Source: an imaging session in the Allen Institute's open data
# Blank screens and one familiar picture raise most of the inhibitory cells in a column of visual cortex

Inhibitory neurons in visual cortex might be expected to work hardest when there is something to see. In this mouse most did the reverse. Of 513 inhibitory cells in the upper layers of primary visual cortex, 62% grew more active when a picture failed to appear, and most of those stayed active through five minutes of blank screen.

The larger surprise came from one of the eight familiar pictures. As it repeated, 59% of the cells settled at a higher level than they held for the other seven. The mouse moved no more than usual and mostly did not lick. Most inhibitory cells in this column therefore seem to hold a sustained level of activity that depends on whether pictures are being shown, and on which one.

## The circuit and the experiment

Other work has established the main players. Parvalbumin cells inhibit the cell bodies of excitatory neurons, and somatostatin (SST) cells inhibit their dendrites. Cells that make vasoactive intestinal peptide (VIP) inhibit SST cells and are inhibited by them in turn. SST cells favour high contrast, which suppresses many VIP cells (Millman et al., 2020, eLife). Layer 1, at the surface, has its own inhibitory cells, and in auditory cortex these too are held in check by SST cells (Abs et al., 2018, Neuron).

This mouse, a five-month-old female, carried the calcium indicator jGCaMP8s in all inhibitory classes at once. Eight planes, each 400 µm wide and from 32 to 288 µm deep, were imaged about nine times a second. Cells that appeared in two planes are counted once, and dim or silent cells may have been missed. No cell's molecular class is known, so every class name attached to these cells below is an inference.

For an hour, natural pictures from the training set flashed for 0.25 s every 0.75 s. Each repeated for a while, and the mouse earned water by licking when it changed. About 4% of flashes were omitted. Five minutes of grey screen came before and after the task, and a short film, shown ten times, ended the session. The mouse caught 53% of changes in the first 48 minutes, against a 10% chance of licking at a repeat. It then quit, catching one of the last 71. It mostly sat or shuffled on its wheel, exceeding 3 cm/s for 18% of the task, typically for under a second at a time.

Activity is given in standard deviations (SD) of each cell's own signal during the task. Responses to preferred pictures began 50 to 75 ms after onset, as expected if screen and microscope were aligned.

## 1. Most cells rise in a gap, above all near the surface

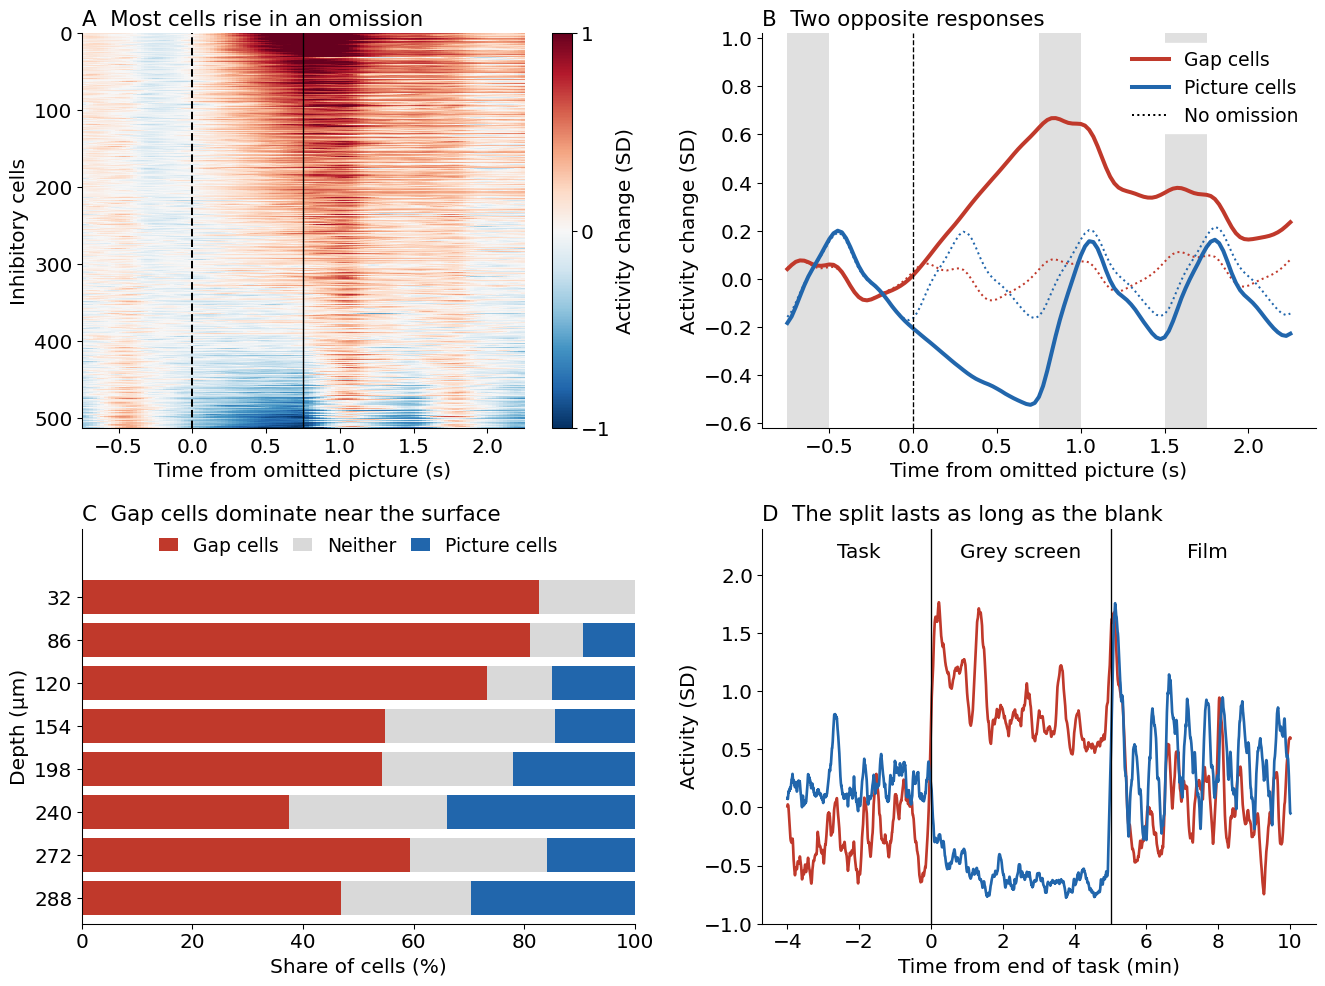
When a picture was omitted, 319 cells (62%) rose compared with an ordinary flash and 87 (17%) fell (panels A and B, with flashes shaded). Ordinary flashes falsely labelled as omissions gave no such cells. I call the first group gap cells and the second picture cells, since 84 of the 87 responded to ordinary flashes. The groups are two sides of a continuous range, and many gap cells also respond a little to pictures.

Gap cells rose by 0.55 SD on average, a median of 12% of baseline fluorescence. They rose when the mouse was still (0.59 SD), when it was moving (0.48) and after it had quit (0.60). The rise neither grew nor faded over the hour. The surrounding mesh of fibres, the neuropil, also brightened, but with all of its signal subtracted 274 cells still rose and 103 fell.

Depth mattered (panel C). Gap cells made up 79% of cells at 120 µm or shallower and 49% at 240 µm or deeper, while picture cells went from 8% to 26%. At 32 µm, in layer 1, 57 of 69 cells were gap cells and none was a picture cell.

VIP cells are known to ramp up during omissions of familiar pictures in this task (Garrett et al., 2020, eLife). But they are a minority of inhibitory neurons and are scarce in layer 1. Ramping here seems too widespread to be theirs alone, and probably includes the resident cells of layer 1. A simple explanation is that both lose the same inhibition when picture-driven SST cells fall quiet.

## 2. The gap response outlasts any plausible surprise

Omission responses are often read as a signal that something unexpected has happened (Najafi et al., 2025, iScience). Gap cells here behaved more like reporters of a blank screen. They began to climb in ordinary intervals too, about a quarter of a second after one picture vanished and as long before the next was due. The picture normally cut the climb short, and an omission let it continue. Its average size did not detectably depend on which picture was missing.

When the task ended, gap cells rose and stayed up (panel D). In the fifth minute of grey they were still 0.89 SD above their late-task level, and picture cells were 0.81 SD below theirs. The direction held for 86% of gap cells and 87% of picture cells, although the mouse was moving slightly less than before. A cell's response to one missing flash predicted its level minutes into the blank (correlation 0.62). Gap cells were also about 7% brighter in the grey period before the task than in the task's first minutes. After a joint surge at the film's first showing, the film pushed gap cells back down and picture cells back up.

Expectation may still contribute, since with a fixed rhythm the climb between flashes could also be anticipation. Gap cells gave back about two fifths of their initial rise during the long blank, and Garrett and colleagues found little VIP ramping with unfamiliar pictures. My reading is that these cells receive a steady drive, which familiar pictures interrupt. A large part of the omission response would then need no prediction about when a picture is due.

## 3. One picture recruits most of the population

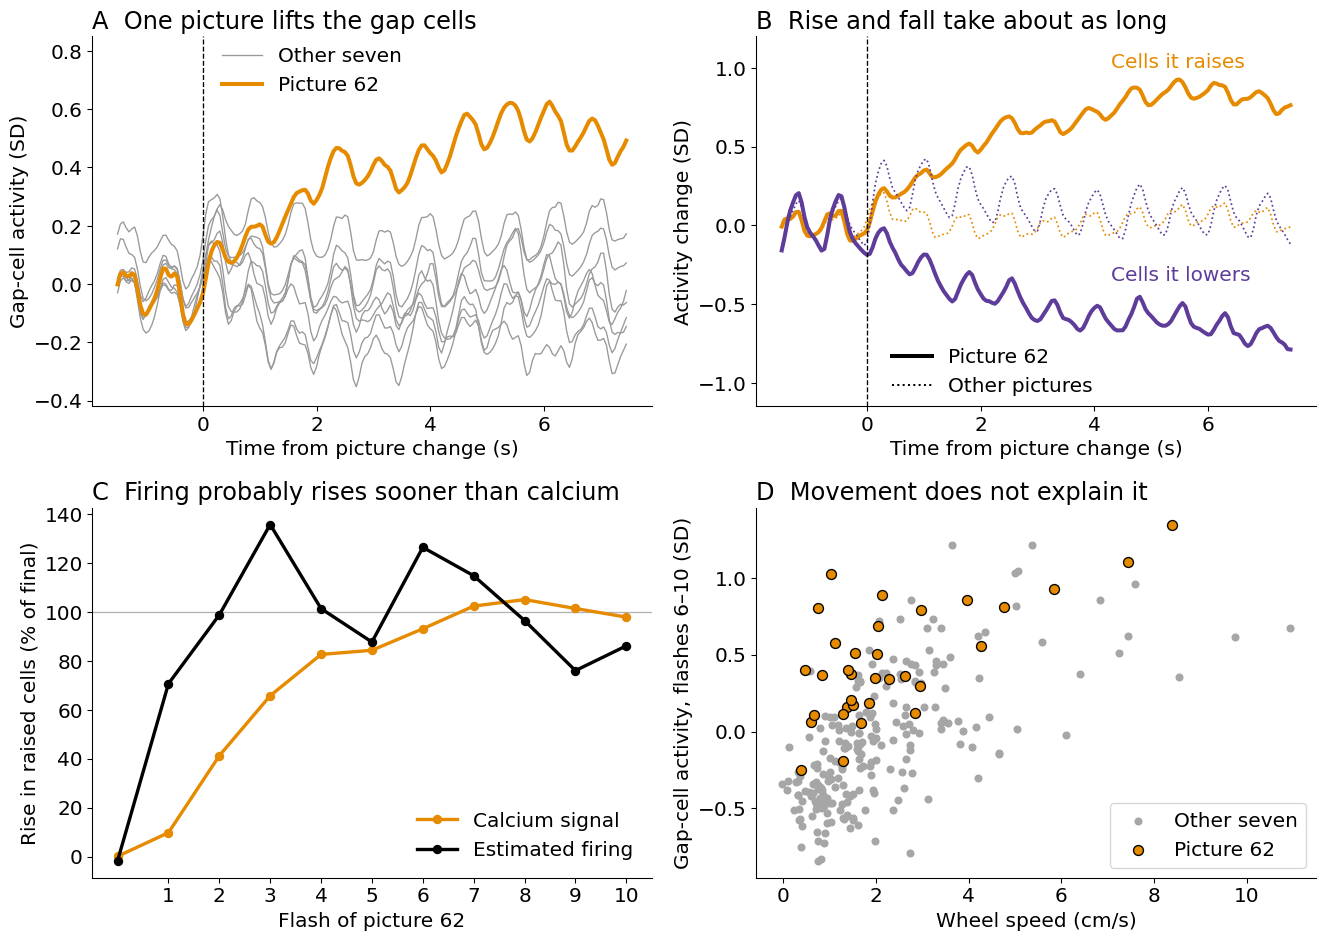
The picture numbered 62 in the Allen set appeared in 33 runs of repeats. By the sixth to tenth flash, 304 cells were more active with it than with the other pictures, and 53 were less active. No other picture raised more than 111 cells, and none of 2,000 shuffles of the runs raised as many as 304. At the other extreme, picture 69 lowered about half of the cells.

With picture 62, gap cells stood 0.51 SD above their level for the other seven pictures (panel A), close to their omission response. They supplied 216 of the raised cells, while picture cells supplied 33 of the 53 lowered ones. Every plane took part, layer 1 least: 36% of its cells were raised, against 56 to 69% elsewhere.

The two sets of cells moved apart at a similar pace (panel B). In runs not used to choose the cells, the raised cells climbed halfway in about 1.4 s and the lowered cells sank halfway in about 1.2 s. The lowered cells already responded weakly to the first flash, 0.12 SD against 0.49 for other new pictures. Much of the slow climb probably reflects accumulating calcium (panel C). The raised cells' calcium signal showed only a tenth of its final rise in the first flash cycle, but a rough estimate of their firing showed about 70%, and the full rise by the second. The circuit may therefore change its level within a flash or two.

Behaviour does not explain the rise (panel D). The wheel turned at 2.3 cm/s with this picture and 2.1 cm/s with the others. The effect was 0.62 SD in runs with little movement, 0.52 in runs without a lick and 0.54 after the mouse had quit. General arousal fits poorly too, because 47 of the 53 cells that this picture lowered were excited by movement. Pupil size was not available, so a contribution from the eye remains possible.

My guess is that picture 62 offers little contrast to the patch of visual field that this column serves. Certain SST cells would then be poorly driven, and their targets released. The picture itself was not available to check. Three results caution against the simplest version of this idea. Two other pictures drove the average picture cell about as weakly on repeats (0.16 and 0.20 SD, against 0.18), yet left gap cells at their lowest. A cell's omission response predicted its response to picture 62 only modestly (correlation 0.36). And omitting picture 62 lifted gap cells by a further 0.49 SD, nearly the usual amount, so this picture does not simply act as a blank. Either a particular subset of picture cells supplies the brake, or this picture also brings excitation that a blank does not.

## 4. Each cell keeps its preferences for the hour

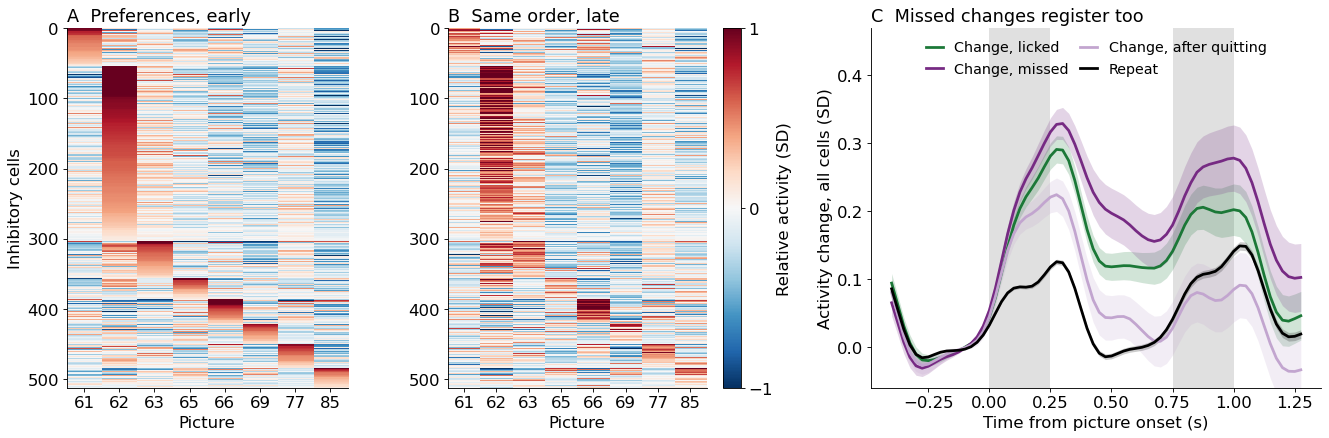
Picture 62 was the largest feature of a detailed pattern of preferences (panels A and B). Sustained activity depended on the picture in 94% of cells. A cell's profile across the eight pictures in the first half of the runs matched its profile in the second half, with a median correlation of 0.87. Halves drawn at random from across the hour did no better (0.86), so the preferences showed no measurable drift. Without picture 62 the match was still 0.83. The single best picture stayed the same in 65% of cells, against 67% for random halves, so most apparent switches reflect variability between runs.

Population patterns from the first 20 minutes identified the repeating picture on 99% of flashes near the end of the task, where chance is one in eight. Picture cells alone reached 99%, gap cells 94% and the layer 1 cells 67%. This stability survived the mouse's loss of interest and a slow shift in focus of 3 to 13 µm.

Gap cells thus carry much information about the picture. Even late in an omission their pattern identified the missing picture 75% of the time, though calcium lingering from earlier flashes could supply this. Fixed connections from tuned neighbours would give stable profiles of this kind. In gap cells, part of the tuning may be a negative image of the cells that inhibit them.

## 5. The cells register changes that the mouse misses

A new picture evoked a larger response than a repeat in both groups: 0.46 against 0.25 SD in picture cells, and 0.17 against 0.04 SD in gap cells. Changes therefore push the two groups in the same direction, whereas omissions pull them apart. The likely source is adaptation: a new picture recruits excitatory inputs that have been resting.

Whether the mouse licked depended strongly on the new picture. While working, it caught 21 to 26% of changes to three pictures, including picture 62, and 60 to 87% of changes to the other five.

The size of the cells' response did not predict the lick (panel C). Averaged over all cells it was 0.24 SD for caught changes and 0.28 SD for changes missed while the mouse was still working, a difference within chance, even when compared picture by picture. Repeats gave 0.09 SD. The population identified the new picture from its first flash on 99% of catches, 98% of misses and 97% of changes after the mouse had quit. The response was about a quarter smaller after quitting, though motivation and elapsed time cannot be separated here.

This column thus had the new picture's identity on nearly every miss. The failures may have arisen in later circuits, perhaps ones that favour some pictures over others, but nothing here shows that the mouse relies on these cells.

## 6. Movement lifts both groups, and gap cells for longer

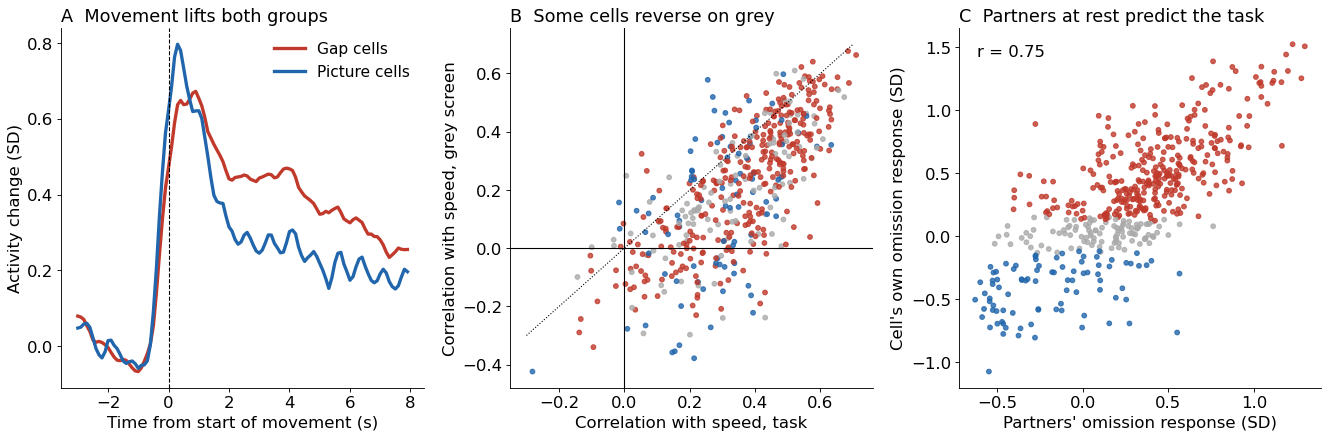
If the two groups simply opposed each other, movement should raise one and lower the other. It raised both (panel A). During the task 471 cells (92%) increased with wheel speed and only 12 decreased. The groups rose together and were at or near their peaks 0.3 to 0.4 s after movement began. Picture cells then fell quickly, keeping a third of that peak 3 to 5 s later. Gap cells held their peak until about 0.9 s and kept about two thirds. Movement predicted 20% of a typical gap cell's variation from flash to flash, as much as the stimuli did (18%). For picture cells the figures were 10% and 28%.

Movement enlarged the picture cells' flash responses from 0.23 to 0.32 SD and left their preferences largely intact (correlation 0.89). Stray light from the neuropil is an unlikely main cause, since 87% of cells still rose at movement onset with all neuropil signal subtracted. So is brain motion, since cells rose alike whether they brightened or dimmed as the focus drifted.

In some cells the sign depended on the screen (panel B, where red marks gap cells and blue picture cells). Fifty-two cells fell with movement during the first grey period. They tended to fall again during the second, an hour later (median correlation with speed −0.12), but rose with movement during the task (+0.17). Visual input is known to alter how running affects interneurons (Dipoppa et al., 2018, Neuron). Probably movement brings these cells both inhibition and stronger visual excitation, and the excitation wins only when pictures are present.

## 7. A cell's partners at rest predict its role in the task

The cells fluctuated together. Beyond their average responses to the stimuli, pairs correlated at 0.27, against zero for time-shifted signals. One common fluctuation carried 32% of this variability, moved 98% of cells in the same direction and tracked the wheel (correlation 0.69). Allowing for movement and licking left pair correlations of 0.18, or 0.11 with all neuropil signal subtracted.

With movement and licking allowed for, like cells were coupled most closely: 0.23 between gap cells, 0.15 between picture cells and 0.11 across the groups. That last figure fell to 0.03 with all neuropil signal subtracted. On average, then, the groups do not seesaw from moment to moment, though shared drive could hide inhibition between them.

Beneath the common fluctuation, each cell had particular partners, and these were evident before the first picture of the day. The ten cells in other planes that most closely followed a given cell during the opening grey screen predicted its later omission response with a correlation of 0.75 (panel C). Shuffling cells within each depth never gave more than 0.19. The prediction survived allowance for movement (0.77) and for neuropil (0.70), and the same partners predicted the response to picture 62 (0.53).

Partners lay a median of 155 µm apart sideways, and a cell's ten nearest neighbours predicted its omission response poorly (0.24). The groups are therefore interleaved through the column. They also overlap: sharp divisions into two to eight groups reproduced only partly between halves of the task.

Interneurons of the same molecular type are known to fluctuate together in front of a grey screen (Bugeon et al., 2022, Nature). The partnerships here probably reflect cell type and the inputs that go with it, which would make a cell's omission response largely a standing property of its place in the circuit.

## What this column suggests

This one session shows three influences on the same inhibitory cells. Movement raises nearly all of them. The presence of pictures divides them into a picture-driven minority, commoner at depth, and a majority that is more active in blanks. The identity of the picture then sets each cell's sustained level, and for one picture that level was high across most of the column.

Whether the result is more or less inhibition of excitatory neurons cannot be read from these data, because some of the rising cells probably inhibit other inhibitory cells. The proposed release from SST inhibition is also untested. It predicts that the cells lowered by picture 62 will prove to be mainly SST cells, and that a column serving another part of the visual field will be released by a different picture.

